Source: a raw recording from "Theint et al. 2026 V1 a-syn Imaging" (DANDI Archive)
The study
Lewy body dementias involve alpha-synuclein aggregates in cortical neurons and impaired visual perception. The authors inject primary visual cortex (V1) of Thy1-jRGECO1a mice with alpha-synuclein pre-formed fibrils, which seed aggregates, or a control solution, and image the awake mice through a cranial window over the following months.

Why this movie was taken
It is one of many recordings collected to compare spontaneous and visually evoked activity. Mouse 432, awake and head-fixed, 4 months after injection; fibrils or control is not stated. Two-photon imaging, V1 upper layers, 200 µm deep. Left: jRGECO1a fluorescence, brighter when neurons and their processes fire; it does not report aggregates. Right: same field, dF/F against each pixel's 30th percentile, 0% (black) to +84% (white); faint flickering grain is photon noise. By protocol, gratings in one of 8 directions were shown to the opposite eye for 1 s, with 3 s gray between; onsets and directions are not in the file. Excerpt: raw frames 391-990 of 1500 at 10 Hz, 4 averaged per frame (0.4 s), 0 to 59.6 s. Pixels 1.1 µm. Images were rigidly aligned and smoothed; motion in depth remains, bleaching is uncorrected, and orientation may be rotated or mirrored.

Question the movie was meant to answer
Which cells in this field change fluorescence during grating viewing, when, and how strongly?

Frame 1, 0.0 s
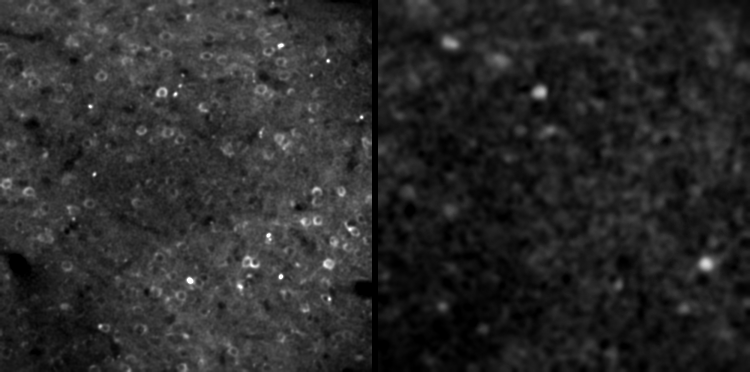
Excitatory neurons in the upper layers of V1, probably layer 2/3 pyramidal cells at this depth, are mostly quiet here, with a few active at once. Their somata appear as rings because jRGECO1a fills the cytoplasm and is largely kept out of the nucleus. The haze between them is neuropil, the mesh of dendrites and axons, and the dark gaps are probably blood vessels. The small, very bright specks are probably indicator accumulated in lysosomes, reported for this sensor in these mouse lines (PMC6181368), and should not be read as synuclein aggregates.

When a neuron spikes, calcium enters through voltage-gated channels, binds the sensor and brightens it; in Thy1-jRGECO1a V1 the signal falls by half in only 0.11-0.18 s (PMC6181368). In healthy V1, each grating direction drives a sparse, tuned subset of cells, with recurrent input and behavioural state adjusting the gain. The recording asks which of these cells respond, and how strongly, in a cortex that may or may not carry seeded aggregates.

Now two well-separated somata show strong dF/F, about 60-70%, each matching a bright ring in the raw image, and a handful of others are weakly raised. Neuropil is modestly above its own baseline, by roughly 9%, so many axons and dendrites may be weakly active although few somata are. Without stimulus times, this firing could be grating-driven or spontaneous.

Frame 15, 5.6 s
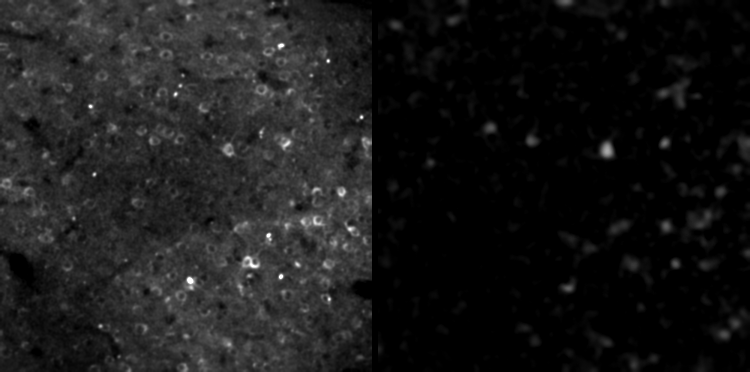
Activity passes between small, changing sets of pyramidal cells, and one set fires together. Both strongly active somata have dimmed by 0.8 s. At 1.2 and 1.6 s at least eight somata rise on one side of the field, the strongest reaching about 80% dF/F; most fade by 2.0 s, while one of them peaks then. Two others light up near one edge at 2.8 s, when one of the original pair is active again. Further cells follow at 3.6 s and 4.8 s. Such transients, mostly fading within about a second, fit brief spike bursts followed by calcium clearance and sensor unbinding.

Neuropil is slightly higher at 0 s than at 0.8 s, so a weak diffuse component was present then. By 5.6 s it has fallen widely, by about 10% from its level at 4.0 s. The resting rings keep their fine structure as it falls, so the neuropil has probably gone quiet rather than moved out of focus. The brightest soma at 5.6 s was already rising at 4.8 s and peaks at 5.2 s, so it is probably firing. The strongest soma of the 1.6 s group is also weakly raised again at 5.2 s, about 4 s after its first rise. That would fit the trial cycle, but one repeat cannot establish it.

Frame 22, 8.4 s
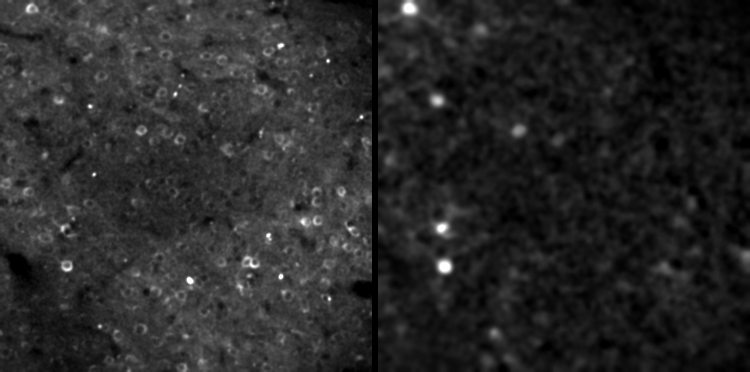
A small group of pyramidal cells now fires nearly together on one side of the field. After a near-silent moment at 7.6 s, several somata rise at 8.0 s. Five are clear by 8.4 s, four of them strongly, and their raw rings brighten in place, so this is calcium entry rather than brain movement. At least one other cell was brighter at 8.0 s and is already fading. Cells with bright resting rings elsewhere stay near baseline.

Neuropil rises across the field at the same time. Axons and dendrites there were probably active too, as expected from shared drive, either a grating to which these cells are tuned or a change in arousal. A single event cannot separate these.

Before this, neuropil kept falling to a low at 6.8 s, partly recovered at 7.2 s and dipped again at 7.6 s. Resting rings and vessels stay aligned through the lull, which supports a real drop in neuropil activity over a displacement. One of the fainter 5.6 s patches marks a soma that peaked at 6.4 s against that silent background, so it was probably real firing.

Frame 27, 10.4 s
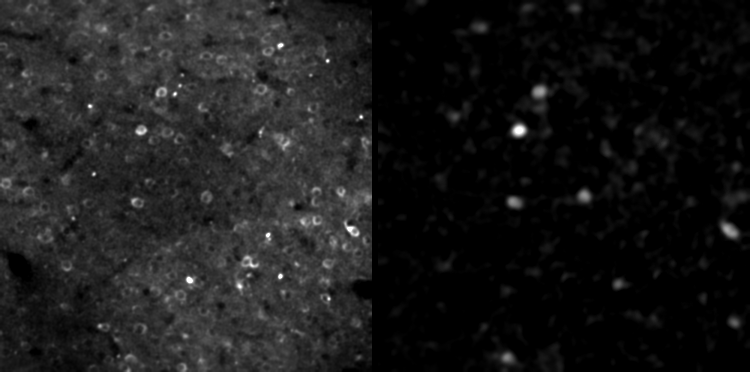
Activity passes from the 8.4 s group to a largely different set of pyramidal cells. Most of the first group dim at 8.8 s and are faint by 9.2 s, with one lingering, as calcium is cleared. Several somata on the opposite side then rise at 9.2 s. They include the soma that was strongest at 1.6 s and weakly raised at 5.2 s, now active again at 9.2-9.6 s: three appearances about 4 s apart, as expected if each grating drives it. An elongated soma stays near the top of the dF/F range through 9.6 and 10.0 s, suggesting sustained or repeated spiking. A faint streak beside another soma may be its active dendrite. One cell bridges both sets: moderate from 8.4 to 9.2 s, it climbs steeply to the top of the range by 9.6 s. Two central cells join at 10.0 s.

The groups rise only about 1.2 s apart, too close to be onset responses to successive gratings 4 s apart. One could be an onset and the other an offset or delayed response, or either could be spontaneous; the recurring soma makes the 9.2 s group the better candidate for grating drive.

Patchy neuropil brightens near the active cells by 9.6 s. Resting outlines change slightly at 9.6-10.0 s, so some brain movement is likely then, but they are already returning at 10.4 s, when neuropil drops for a single step. The somatic dimming at 10.4 s is therefore probably largely real.

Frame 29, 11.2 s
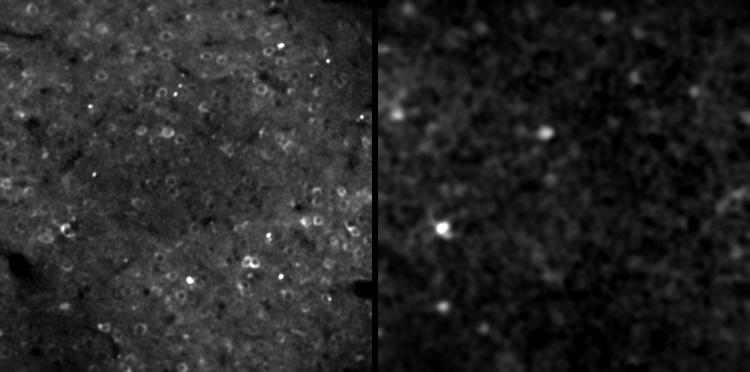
Firing passes to another small set of pyramidal cells while the previous set clears its calcium. The soma that dominated at 10.4 s drops steeply by 10.8 s, as its immediate neighbour starts to rise and becomes one of the strongest cells at 11.2 s. Adjacent cells can thus fire at different times, consistent with the largely intermixed tuning known in mouse V1 (PMC4974656). One of the strong somata of 8.4 s returns, climbing over two steps to the highest dF/F in view, with faint streaks at its edge that are probably proximal dendrites; two others rise more weakly. The strongest cells brighten in place in the raw image.

Neuropil recovers by 10.8 s after its one-step dip. The older somata dim further despite this recovery, so their decline is probably real.

If either the 8.0 or 9.2 s rise marked a grating onset, these cells fired during gray, pointing to spontaneous or delayed activity.

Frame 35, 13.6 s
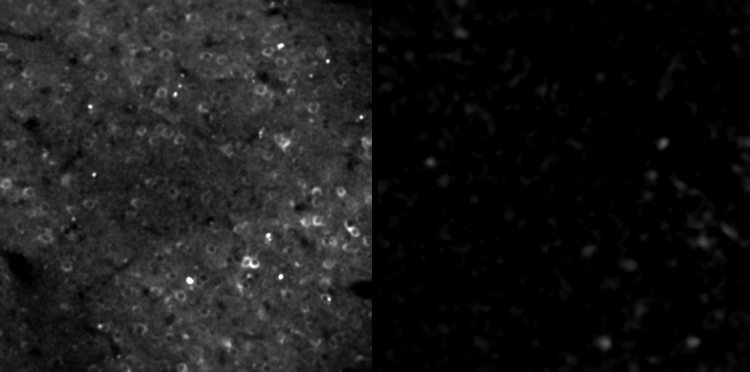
Single pyramidal cells and small groups keep taking turns, and one soma shows a full decay. The strongest cell at 11.2 s stays high at 11.6 s, when processes radiating from it become clearer, supporting the dendrite reading. It then dims stepwise until hardly visible at 13.2 s, as expected when spiking slows and calcium is cleared. Two neighbouring somata near one edge are bright together at 11.6 s and faint by 12.0 s. Neuropil dips then too, but the pair stays dim when it recovers at 12.4 s, so their decay is probably real.

One of the two somata active at 0 s, near baseline at 12.0 s, is intensely active at 12.4 and 12.8 s, its raw ring brightening in place, then falls by 13.2 s. Its rise comes about 4 s after the 8.4 s group, matching the trial cycle, but one interval cannot establish visual drive.

At 13.6 s neuropil falls field-wide while resting rings and vessels keep their outlines, so the neuropil has probably quieted. Against it, the soma of 1.6, 5.2 and 9.6 s is weakly raised once more, at 13.2-13.6 s. It has now risen at about the same point of four successive 4-s cycles, which makes weak grating-driven firing likely there.

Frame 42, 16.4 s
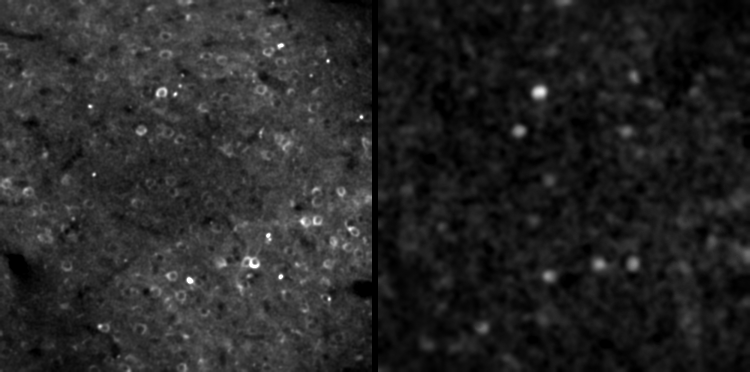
Pyramidal cell firing returns as a new small group becomes active, ending about 2 s of near silence. Neuropil stays depressed from 13.6 through at least 15.2 s, lowest at 14.8 s, and is largely restored by 15.6 s. The resting outlines do not change with it, so dendrites and axons were probably less active, perhaps through suppression after a grating or a lull in arousal. One central soma stands out at 14.0 s and is nearly gone by 14.4 s, so it probably fired a brief burst.

Another soma peaks at 15.6 s and fades. At 16.0 s the soma that led at 12.4 s reaches the top of the dF/F range again within one step, its raw ring brightening in place, as expected from a strong burst. It is still strong at 16.4 s, when a nearby soma and three distant ones join.

This group follows the 8.0-8.4 and 12.4 s rises at roughly 4-s spacing, and the same soma leads twice, so it is tied to the trial cycle more clearly than before. Firing between these times and possible arousal changes still leave grating drive unproven.

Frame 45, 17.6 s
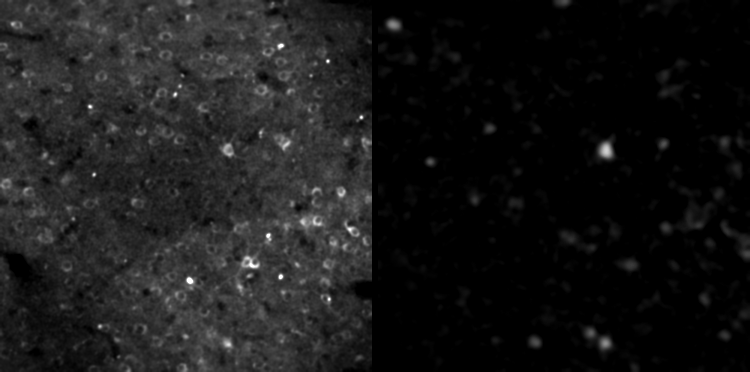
Firing passes from the 16.0-16.4 s group to a different set of pyramidal cells. The strongest earlier soma halves roughly by 16.8 s and is nearly gone by 17.2 s, a plausible calcium decay. Two of the three distant somata drop within a single step, while the third stays bright through 16.8 s. One central soma starts weakly at 16.8 s and surges at 17.2 s, its raw image brightening in place and a short process at its edge suggesting an active dendrite; it was also active at 5.2 s and 9.2-10.0 s. Several scattered cells join it, among them the soma that has risen near this point of each earlier cycle, now at about 40-45% dF/F.

At 17.6 s neuropil falls again with no change in the resting outlines. Both of these somata stay bright against it, so they are probably still firing or holding high calcium.

This handover comes about 1.2 s after the 16.0 s rise, as between 8.0 and 9.2 s, and partly recruits the same cells as at 9.2 s. The later set is therefore a candidate grating response, with the earlier set coming before it in gray; onset followed by offset responses remains an alternative.

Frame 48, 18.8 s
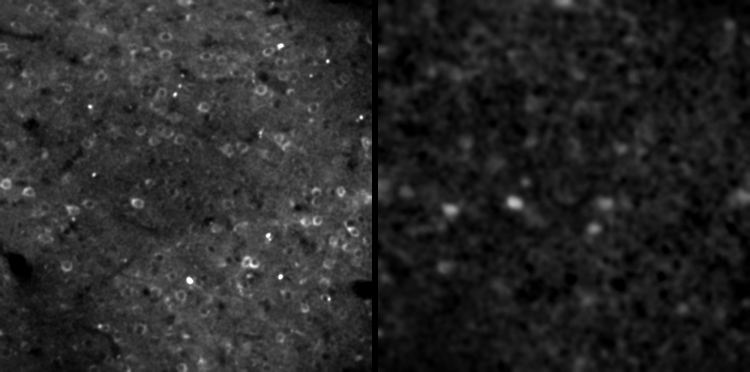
Pyramidal cells hand activity to a new small group as neuropil recovers. Neuropil is largely restored by 18.0 s, yet the dominant central soma drops steeply at that step and fades further by 18.4 s, so its calcium is falling. The recurring soma on the same side falls from about 45% to under 20% within the same 0.4 s. The half-decay of 0.11-0.18 s measured for jRGECO1a in these mice (PMC6181368) allows so fast a fall, so both bursts have probably just ended.

A soma at the field edge is strong at 18.0 and 18.4 s, then dims. A small central soma flashes at 18.4 s and is weaker by 18.8 s, when a close neighbour and another soma farther along surge, their raw rings brightening in place, as expected from new spiking. Two others are also raised, one already rising at 18.4 s.

Neuropil is slightly higher by 18.8 s, perhaps from shared input. Whether a grating began near 16.0 or near 17.2 s, this group is firing during gray, so it is probably spontaneous or a late response.

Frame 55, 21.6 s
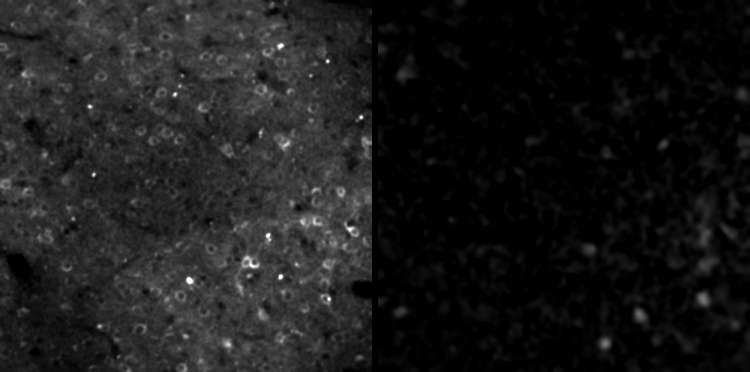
Two pyramidal cells now lead a new episode, which then gives way to cells in another part of V1. The 18.8 s group is mostly faint by 19.2 s, when a different soma fires strongly; it returns to a low level by 19.6 s. An upper central soma, the one that led at 12.4 and 16.0 s, and one cut by the field edge rise at 19.6 s despite falling neuropil, and both are intense at 20.0 s. The central cell is faint by 20.8 s while the edge cell is still bright, suggesting longer or repeated spiking.

The central soma has now risen in three successive 4-s cycles, adding support for a trial-linked process. Several other somata, including the recurring one and two that were strong at 9.6 s, appear together at 21.2 s, and most hold at 21.6 s, a third handover about 1.2 s after such a rise. Their return at the same point of the cycle is what repeated grating drive would produce.

Neuropil dips at 21.6 s, more mildly than at 13.6 and 17.6 s. These drops also keep a 4-s spacing, directly after the later group fires, while the resting outlines stay put. They probably reflect reduced activity in dendrites and axons rather than movement.

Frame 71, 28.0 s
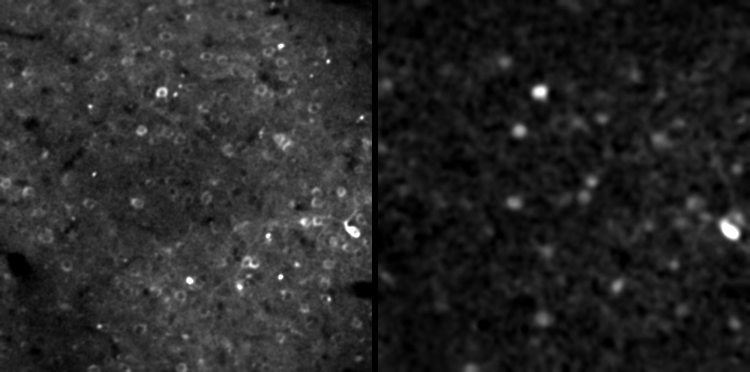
Pyramidal cells across the field now fire together against raised neuropil, a co-activation about as broad as that at 9.6-10.0 s. One elongated soma near the field edge, the one active then, reaches the top of the dF/F range; its cell body and a thin process rising from it, probably a dendrite, brighten in the raw image, so this is strong calcium entry. It was moderately bright at 26.0 s despite collapsed neuropil but near baseline at 26.8 s, so its climb from 27.6 s is probably a new burst.

The upper central soma of 12.4, 16.0 and 20.0 s is the clearest repeater: rising at 22.8 s, intense at 23.6 s, weak by 25.2 s, then intense again at 27.6-28.0 s. It has led five cycles in a row, so it follows the trial cycle, though successive gratings may differ in direction and arousal or anticipation could drive it. A cluster of neighbouring somata at the opposite edge fires between 22.0 and 23.2 s, and one of a touching pair of somata fires strongly at 25.2 s.

Neuropil collapses again from 25.6 s and remains low at 26.8 s, right after that 25.2 s activity. The resting outlines hold, so both this silence and the recovery by 28.0 s are probably real changes in activity.

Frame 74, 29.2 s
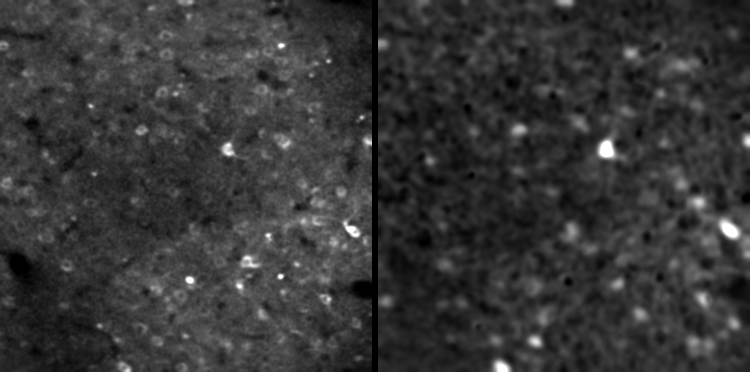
Pyramidal cells change partners again, now with the broadest rise so far in both somata and neuropil. The upper central repeater weakens by 28.4 s, as a moderately active soma strengthens and another appears; the latter stays bright through 28.8 s and has faded at 29.2 s. A central soma, the one that surged at 17.2 s, starts at 28.8 s and reaches the top of the range at 29.2 s with a short process, probably a dendrite. The elongated edge cell dips at 28.4 s, then climbs back, consistent with renewed spiking rather than one slow decay.

This is a fourth handover about 1.2 s after a rise, and it again brings back cells of the later set, so a repeating early-then-late sequence gains support.

Neuropil is about 14% above its usual level at 29.2 s, making its rise at 28.0 s modest by comparison. Shared input or arousal could raise it. Here, unlike during the neuropil collapses, resting outlines change clearly and several probable lysosomal specks dim together, so the brain has probably moved too, and weaker new somata are uncertain.

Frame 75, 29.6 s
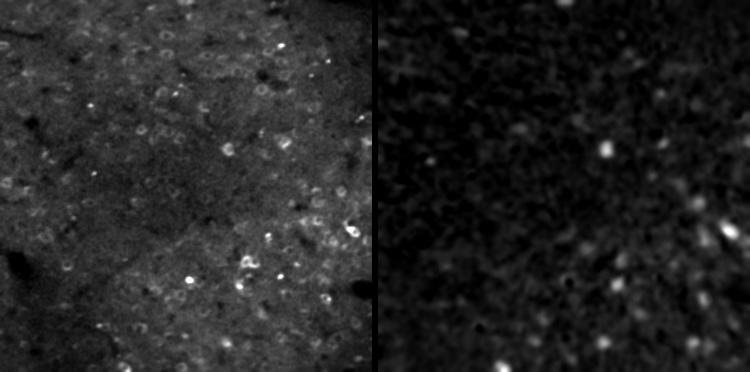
Pyramidal cells hold their activity mainly on one side of V1 while neuropil falls back from its 29.2 s peak. It remains slightly above its usual level, so this is the end of an unusually strong rise rather than another silence. The central soma falls somewhat from its 29.2 s peak but stays strong; its burst has probably ended, with calcium still clearing. Its short process disappears and its ring looks rounder, and resting outlines elsewhere have not yet returned to normal, so displacement still contributes. The elongated edge cell is still among the brightest, consistent with continuing spikes or slow clearance.

On the active side the recurring soma brightens to more than 50% dF/F despite the falling neuropil, matched in the raw image, while a nearby cell fades. It fired at this same point of the cycle at 17.6, 21.6 and 25.6 s, so genuine firing is more likely than a cell moving into focus.

The same soma rising every 4 s is stronger evidence for grating drive than neuropil timing alone.

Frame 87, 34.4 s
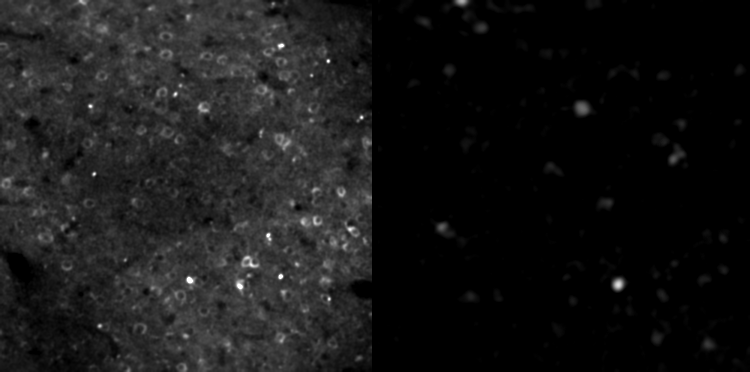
Pyramidal cells keep trading activity, and then a group seen in the first seconds returns. By 30.4 s the elongated edge cell and central soma have faded, and two somata on the opposite side fire strongly, their raw rings brightening; both drop by 31.2 s. A third cell there lasts from 30.0 to 32.4 s, suggesting repeated spiking. At 32.0-32.8 s neuropil rises modestly, but few somata respond strongly, so the early part of this cycle recruits few cells.

At 33.2-33.6 s the recurring soma reaches about 80% dF/F, its strongest since 1.6 s, and several cells that fired with it at 1.2-1.6 s fire with it again. The interval is 32 s, the length of eight 4-s trials. If the eight directions run in a fixed order, the same direction would have just come round, and these cells would be tuned to it.

At 34.0-34.4 s neuropil collapses almost completely, as it has after several of these later groups. Resting outlines, disturbed since 29.2 s, return to normal, so the brain has probably settled, and with the haze gone many rings look sharper. One soma, bright at 30.4 s and faded by 32.8 s, is strong again despite the collapse, so it probably fired anew.

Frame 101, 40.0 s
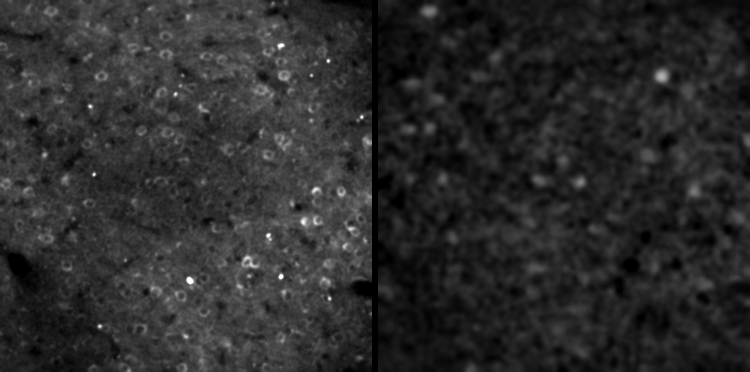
Pyramidal cells emerge from a near-silent spell at 35.2 s and fire in short turns before neuropil brightens field-wide at 40.0 s. One soma near the edge is strong from 36.0 to 36.8 s and faint by 37.2 s. Another, beside a probable lysosomal speck, surges at 36.8-37.2 s; it last fired this strongly at 4.8-5.2 s, 32 s or eight trials earlier, so it too may be tuned to a direction that has come round again. By 38.0 s a group in the upper half is active, with neuropil raised around it first, and most of it fades by 39.2 s. Its central soma was also bright at 34.4 s, a near-4-s return.

The 40.0 s rise falls on the roughly 4-s series, yet only one soma stands out and a few central ones rise modestly. Shared input or arousal could raise neuropil without strong somatic spiking. A pair of bright rings and several specks sit below their surroundings in dF/F, as inactive cells and calcium-insensitive specks would when the neuropil around them brightens; the outlines themselves do not shift. The early neuropil rise is therefore probably real, but it singles out few cells and is poor evidence for tuned grating responses.

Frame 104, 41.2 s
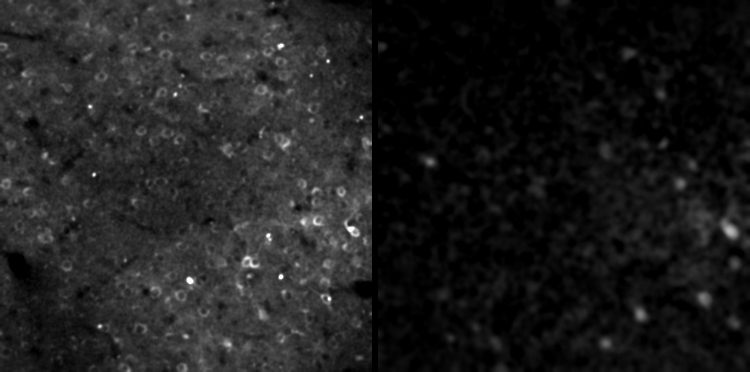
Pyramidal cells hand activity from the upper and central field to a group near one edge. The soma that stood out at 40.0 s fades within one step. A central one, already raised, peaks at 40.4 s and declines by 40.8 s, as expected from a brief burst. The elongated edge cell of 9.2-10.4 s and 28.0 s starts rising at 40.8 s and is strongest at 41.2 s, its body and thin process bright in the raw image. Because it rises before the main neuropil drop, it is probably firing anew.

Three other somata on that side rise at 41.2 s as neuropil falls. They and the edge cell also fired at 9.2-9.6 s, exactly 32 s before. This is the third set, after those at 33.2 and 36.8 s, to return eight trials after an earlier appearance. Movement would hardly select a different set of cells each time and then repeat it, so tuned responses to gratings shown in a fixed order of directions are the best explanation.

Neuropil stays patchily raised beside the edge cell, perhaps in local dendrites and axons. The handover again comes about 1.2 s after a neuropil rise, which places the grating at the later set.

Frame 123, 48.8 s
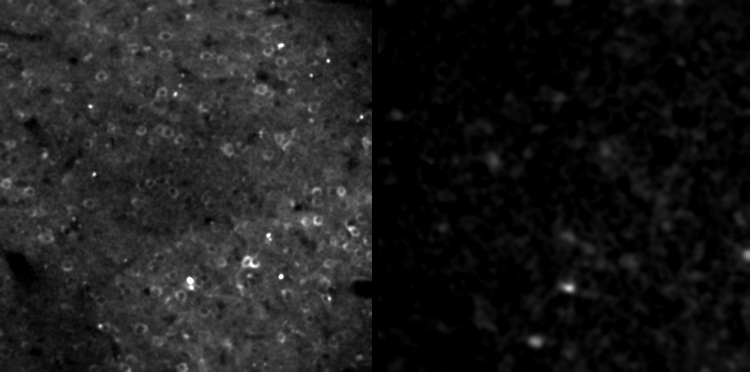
Pyramidal cell firing builds across one side of V1, nearly disappears, and then resumes. By 42.4 s the lower group and edge cell of 41.2 s have faded, and a cluster on the opposite side is active, led by one strong soma that fires again at 43.2 s. At 43.6 s its close neighbour is bright instead, alongside several others, as neuropil rises across the field. Shared drive or arousal probably contributes.

From 44.4 to 46.8 s almost all somata and neuropil are near baseline, with resting outlines unchanged, so the network is probably quiet. The main exception is the soma that rises every cycle, which reaches about 60% dF/F at 45.2 s, on schedule. The upper central repeater then reaches the top of the range at 47.6 s, its whole ring brightening while neuropil stays low: convincing evidence of a strong burst. It is near baseline by 48.8 s, when an edge cell and two lower somata are bright. One lies beside a probable lysosomal speck and last fired at 36.8-37.2 s; the other fired at 17.2 s, 32 s earlier.

Activity such as that at 42.4 s follows a tuned-looking group by more than a second and falls in gray, so much of this interval's firing is probably spontaneous.

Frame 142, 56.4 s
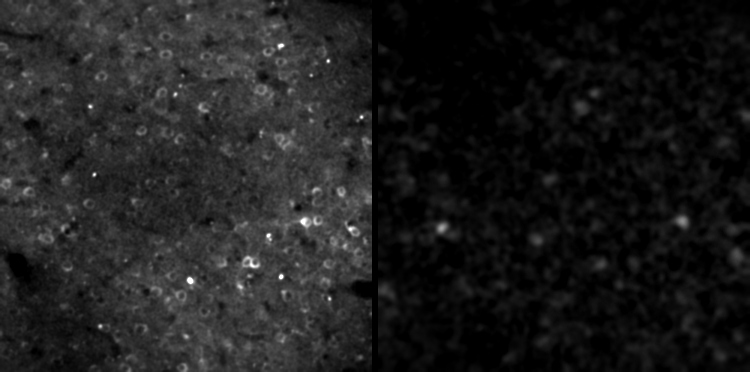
Pyramidal cells go through two rounds of co-activation, each following a near-silent moment. At 49.6-50.4 s neuropil and somata collapse together, with only two lower somata still bright; by 51.2 s neuropil is raised across the field and many somata brighten moderately. By 52.8 s only a few cells stand out, including a central one whose raw ring brightens, and a branching streak near one edge is probably a dendrite. At 53.2-53.6 s the recurring soma and a neighbour active with it at 21.2-21.6 s fire again, another set returning after 32 s. A second collapse at 53.6-54.8 s follows directly, before another mixed rise at 55.2 s, whose strongest inner soma has dimmed by 56.4 s.

One soma beside a probable vessel peaks at 52.4 s, is lost at 54.0 s, partly back at 55.2 s and strong again at 56.4 s. It fires in gray rather than with the returning set, so spontaneous or state-driven bursts are more likely than tuned responses. A distant ring builds up in place from about 55.2 s and is still bright at 56.4 s, supporting real firing there.

Both collapses come just after the expected grating time and leave resting outlines in place. Transient suppression of neuropil after a grating is a plausible cause; arousal is another.

